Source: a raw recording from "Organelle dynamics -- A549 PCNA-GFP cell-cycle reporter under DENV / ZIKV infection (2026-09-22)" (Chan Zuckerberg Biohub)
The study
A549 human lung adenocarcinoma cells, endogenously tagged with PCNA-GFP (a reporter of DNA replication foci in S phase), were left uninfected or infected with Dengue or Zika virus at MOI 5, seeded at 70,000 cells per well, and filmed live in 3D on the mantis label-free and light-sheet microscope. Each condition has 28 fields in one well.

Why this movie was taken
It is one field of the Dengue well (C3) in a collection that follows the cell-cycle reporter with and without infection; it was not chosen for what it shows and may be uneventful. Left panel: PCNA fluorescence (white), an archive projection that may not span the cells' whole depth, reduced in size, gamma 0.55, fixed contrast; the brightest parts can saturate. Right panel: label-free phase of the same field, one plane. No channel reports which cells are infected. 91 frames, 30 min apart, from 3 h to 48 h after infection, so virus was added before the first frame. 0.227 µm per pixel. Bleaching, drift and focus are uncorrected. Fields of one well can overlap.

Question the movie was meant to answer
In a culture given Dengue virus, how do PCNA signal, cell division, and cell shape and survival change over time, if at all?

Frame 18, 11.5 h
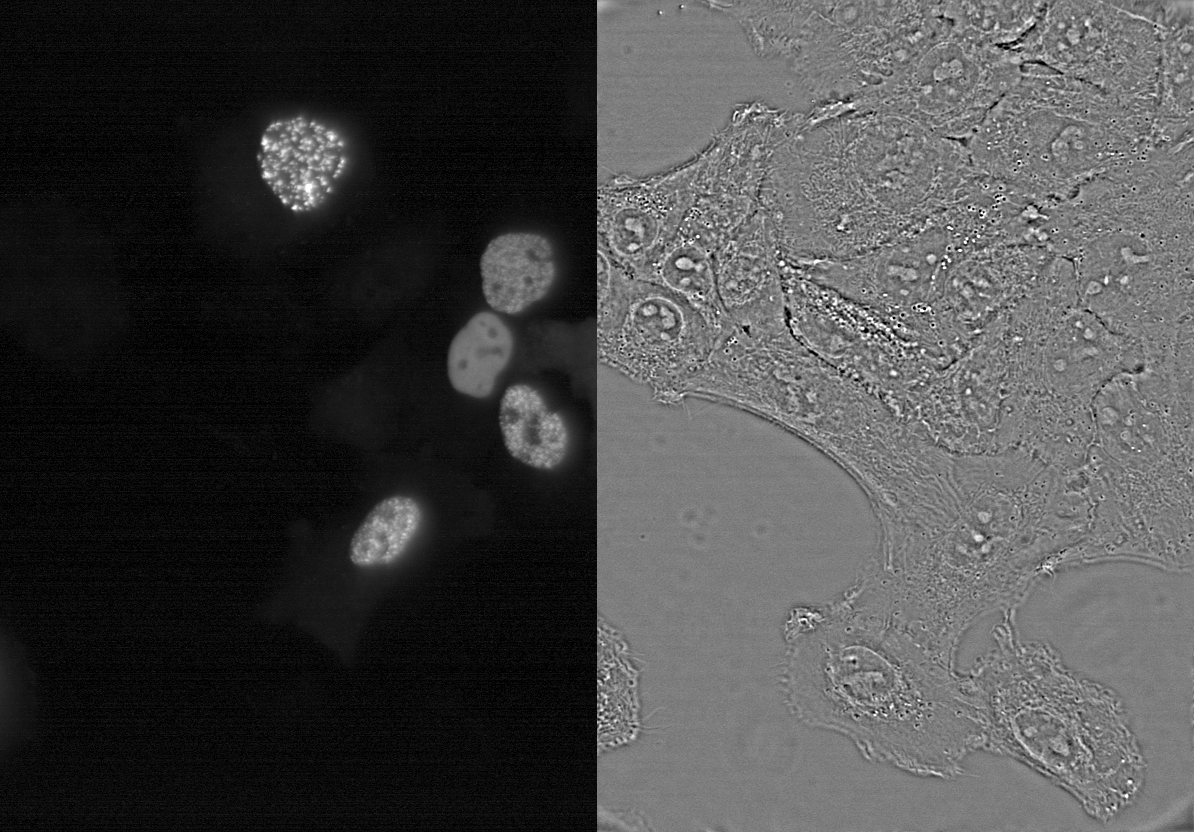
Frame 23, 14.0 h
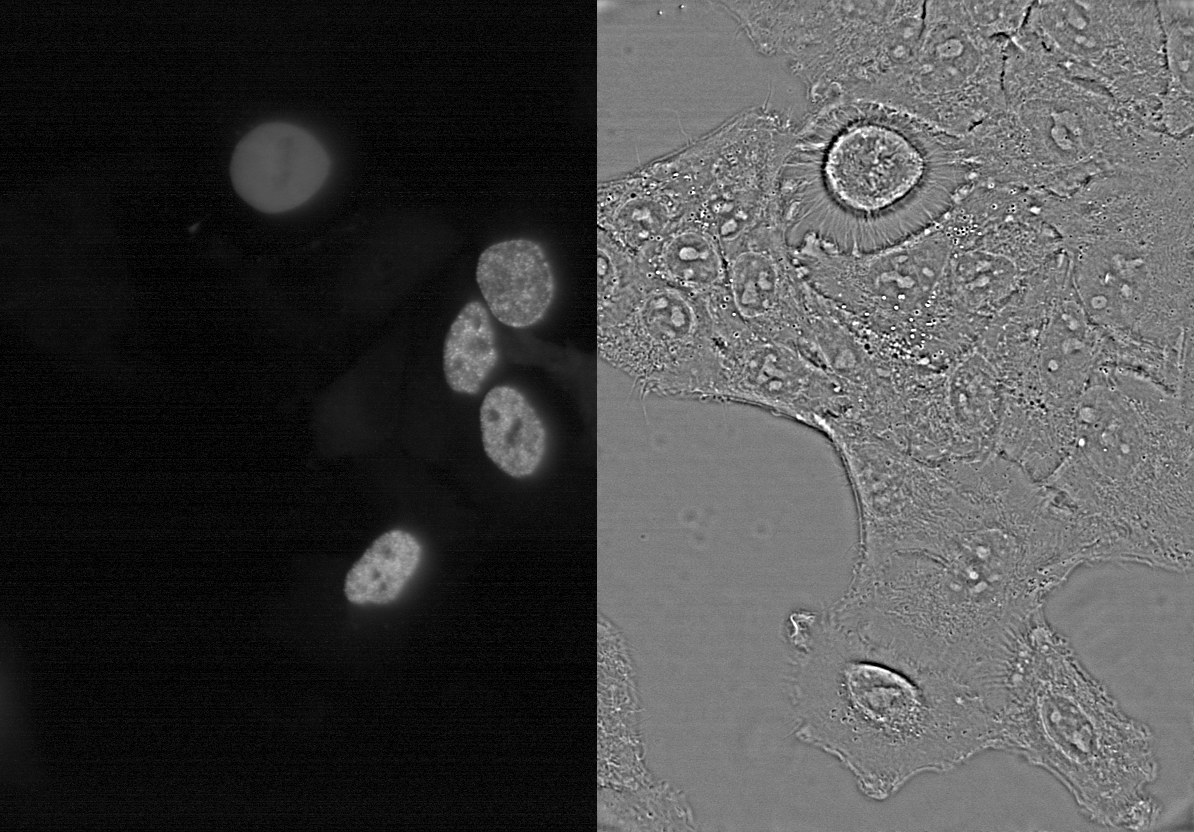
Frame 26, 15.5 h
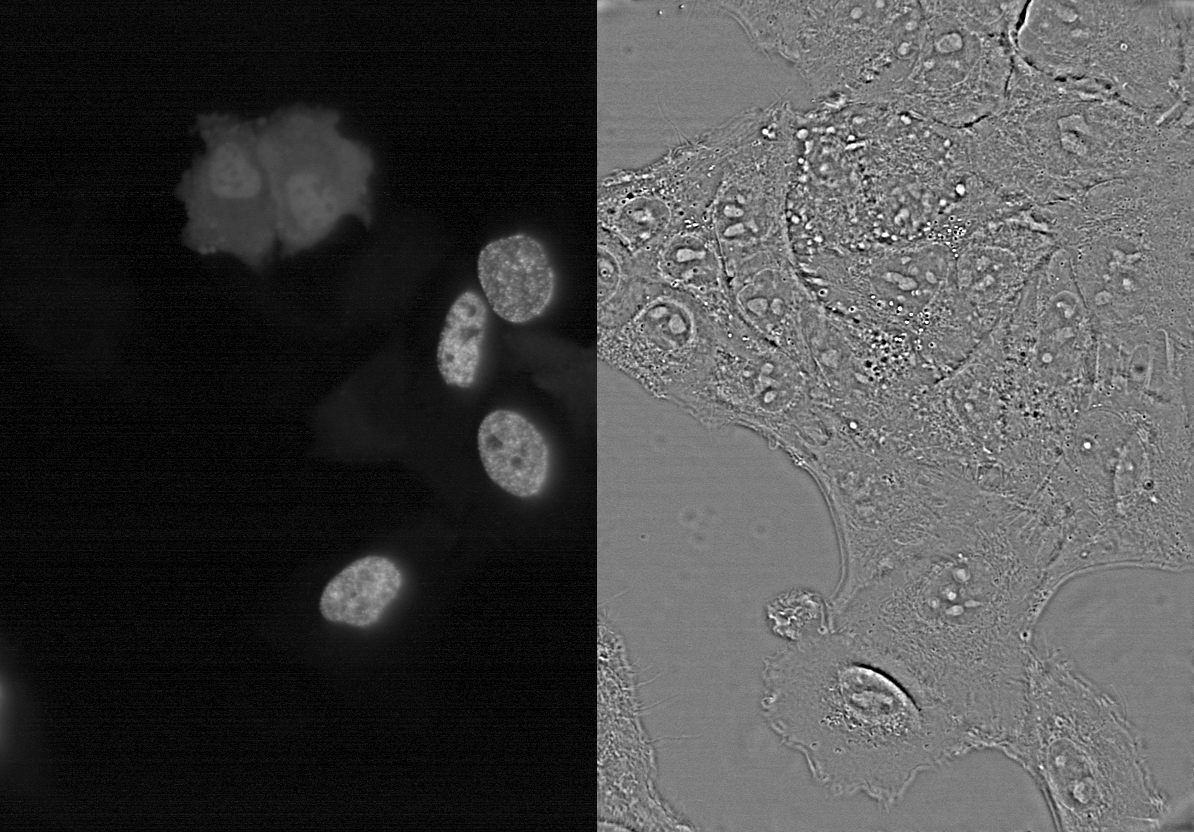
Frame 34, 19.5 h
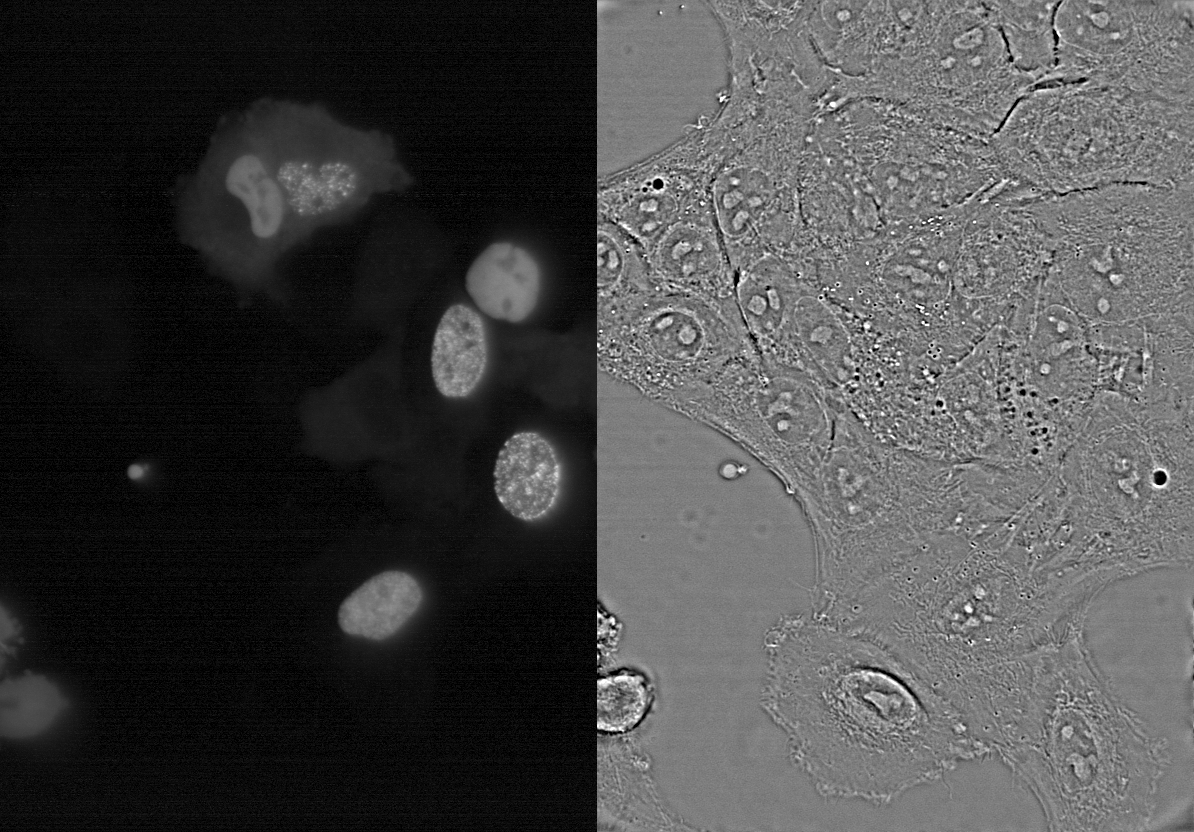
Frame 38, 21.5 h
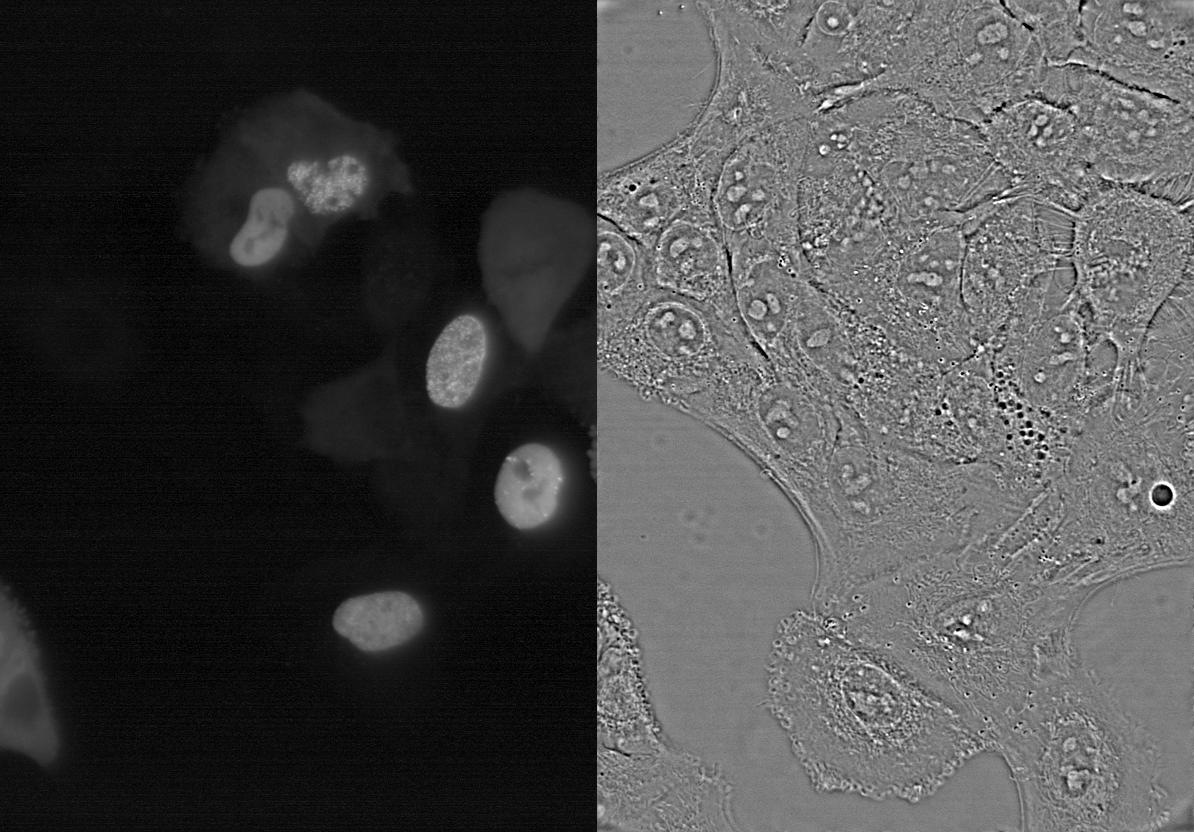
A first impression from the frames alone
Replication foci fade in mid S without the late pattern, in cells that entered S from 11.5 h on. Seen: the three labelled cells in S by 10.5 h pass from coarse foci to a dim fine mesh, then to a rim with distinct foci, then to few large bright foci, and they divide. Three nuclei that enter S at 11.5, 14 and 19.5 h show coarse foci, fade to mesh, grain or smooth PCNA, and never show the large foci or divide. The mesh stage itself is normal, so these nuclei seem to fail at the step from mesh to late foci. They fade about 5-9 h into S but at different clock times (from about 16.5, 21 and 27 h), which fits a failure tied to progress through S better than one sudden event in the well. Established: late S normally gives fewer, larger PCNA foci in heterochromatin. Inference: a condition that builds up after about 11 h, possibly infection, nucleotide shortage or checkpoint signalling, blocks late-origin firing or clamp retention. There are only three cells per group, infection status is unknown, and poor focus or a brief late stage could mimic it.

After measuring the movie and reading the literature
Replication spots vanish halfway in some Dengue-well cells
In two Dengue-treated fields, 6 of 9 nuclei seen to start copying their DNA lost most of the bright PCNA spots that mark copying, and never showed the late-stage pattern or divided, whereas all 9 uninfected nuclei followed in the same way reached the late stage; whether the virus itself caused this was not tested.

First, what is missing. No channel shows infection, there is one well per condition, and neither DNA synthesis nor DNA content was measured. A viral cause and a true halt in copying are therefore inferred.

A cell copying its DNA shows PCNA in a fixed order: coarse foci, a fine mesh with a bright rim, a few large late foci, then smooth PCNA and mitosis. I measured focal contrast in tracked nuclei to ask whether some Dengue-well cells leave that order.

Some do. In the main movie two nuclei with S entry seen run the whole programme, peaking at 24-28% before dividing. Three others enter S at 11.5, 14 and 19.5 h, show normal early foci, then drop below 9% at about 17, 22 and 28 h. None shows late foci or divides by 48 h. The first reader saw this correctly, except that the faded state is not the normal mesh, which holds 10-14%, but weaker grain or smooth PCNA.

A second Dengue field has two clear cases and one partial one, whose contrast later rebounds to 11%. In all, 6 of 9 Dengue-well nuclei with S entry seen fail, against 0 of 9 uninfected. A third Dengue field was uninformative and one Zika-well nucleus completed the pattern.

Could the display have made this? The fluorescence is a reduced projection and raw stacks were not checked. Edges hardly change as foci vanish, and nucleoli and neighbours stay sharp. Artificial blur usually softened edges below those of failed nuclei, but one blurred nucleus stayed within their range, so focus is unlikely rather than excluded.

The reader proposed a block at the mesh-to-late step. One adjacent pair argues for a cell-wide event instead: they entered S about two hours apart and lost foci within half an hour, while a neighbour began S a few hours later. But the main-movie sisters faded five hours apart, so this rests on one pair.

The trigger is open. Dengue-4 arrests translation in A549 through PKR in this time window, and that stress response slows forks. PCNA falls in failed nuclei, but the rates overlap with some other nuclei, including one control, so this is weak support. Checkpoint signalling, nucleotide shortage or a well effect would also fit.

S-phase arrest by RNA viruses is known, and a low-dose Dengue-4 study in other cells reports unchanged proliferation markers. I found no report of PCNA focus loss followed live in Dengue-treated cells. EdU, DNA content and viral antigen staining, raw stacks and counts across all 84 fields would decide.

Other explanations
Weights add to 100% with the main explanation (55%).

1. Well effect without infection of that cell (inoculum, dying neighbours, plating), 15%. One well per condition cannot exclude it; the shorter complete S phases in the main movie show that wells or fields may differ.

2. The reader's block at the mesh-to-late step (late-origin firing), 12%. For: most loss occurs 5.5-9.5 h into S. Against: time to loss varies, the adjacent pair fade together despite staggered entry, and mid-S mesh contrast is itself lost.

3. A quick normal end of S and G2 arrest, 8%; most plausible for t11, which becomes smooth with clear nucleoli. Against: no late foci at any 30-min frame. DNA content would decide.

4. Phototoxicity or bleaching, 5%: control cells imaged on the same schedule finish S.

5. Focus, projection or compression, 5%: see the edge data; raw stacks not examined.

Checkpoint signalling, DNA damage and nucleotide shortage are alternative mechanisms inside the main explanation, not separate outcomes. The late bright spots in 0061 t4 could be repair foci, untested.

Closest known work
Nearest for the system: PMC10653888 (opened in passages). Dengue-4, not Zika, causes PKR-dependent translation arrest in A549, with eIF2alpha phosphorylation after 12 h and peaking at 24 h. Same cells and time window; the passages read do not treat S phase or PCNA.

Nearest for the phenomenon: PMC9937006 (opened in passages). Coronavirus nsp12 and nsp13 raise S-phase content, and infection gives S and G2/M arrest by flow cytometry. Different virus; no live single-cell foci in the passages read.

Against it: PMC13462168 (opened, main text). Dengue-4 at MOI 0.1 in Vero and Huh7 raises gammaH2AX from 48 h and suppresses repair genes, but reports unchanged proliferation markers. No S-phase imaging.

PMC7366693 (opened in passages): the integrated stress response slows forks within 1 h through histone shortage, in U2OS; virus link only suggested.

Abstract or opening only: PMC9469085 (Neospora S-phase arrest with PCNA sub-phases), PMC9093132 (Zika DNA damage and unscheduled mitosis), PMC5464964 (endogenous PCNA reporter).

What is left as new: the single-cell, live timing of focus loss within S in a Dengue-treated culture.

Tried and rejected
Focus loss: disfavoured, not excluded, since one blurred control keeps a sharp edge. Bleaching: disfavoured; three long-followed control nuclei are flat, one falls 2.0% per hour. A fixed step in S: disfavoured by one adjacent pair. C_3_0106 as a repeat: rejected, edge nucleus. Zika specificity: dropped, one nucleus only. PCNA decline as proof of translation arrest: dropped, it overlaps with controls. Automatic S-end times failed for U7 t0 and t5; image strips were used. U7 t9 and t10 were unfinished at 48 h and not counted. U6 t9 entered the view from the edge at about S entry (27-28.5 h) and is counted.

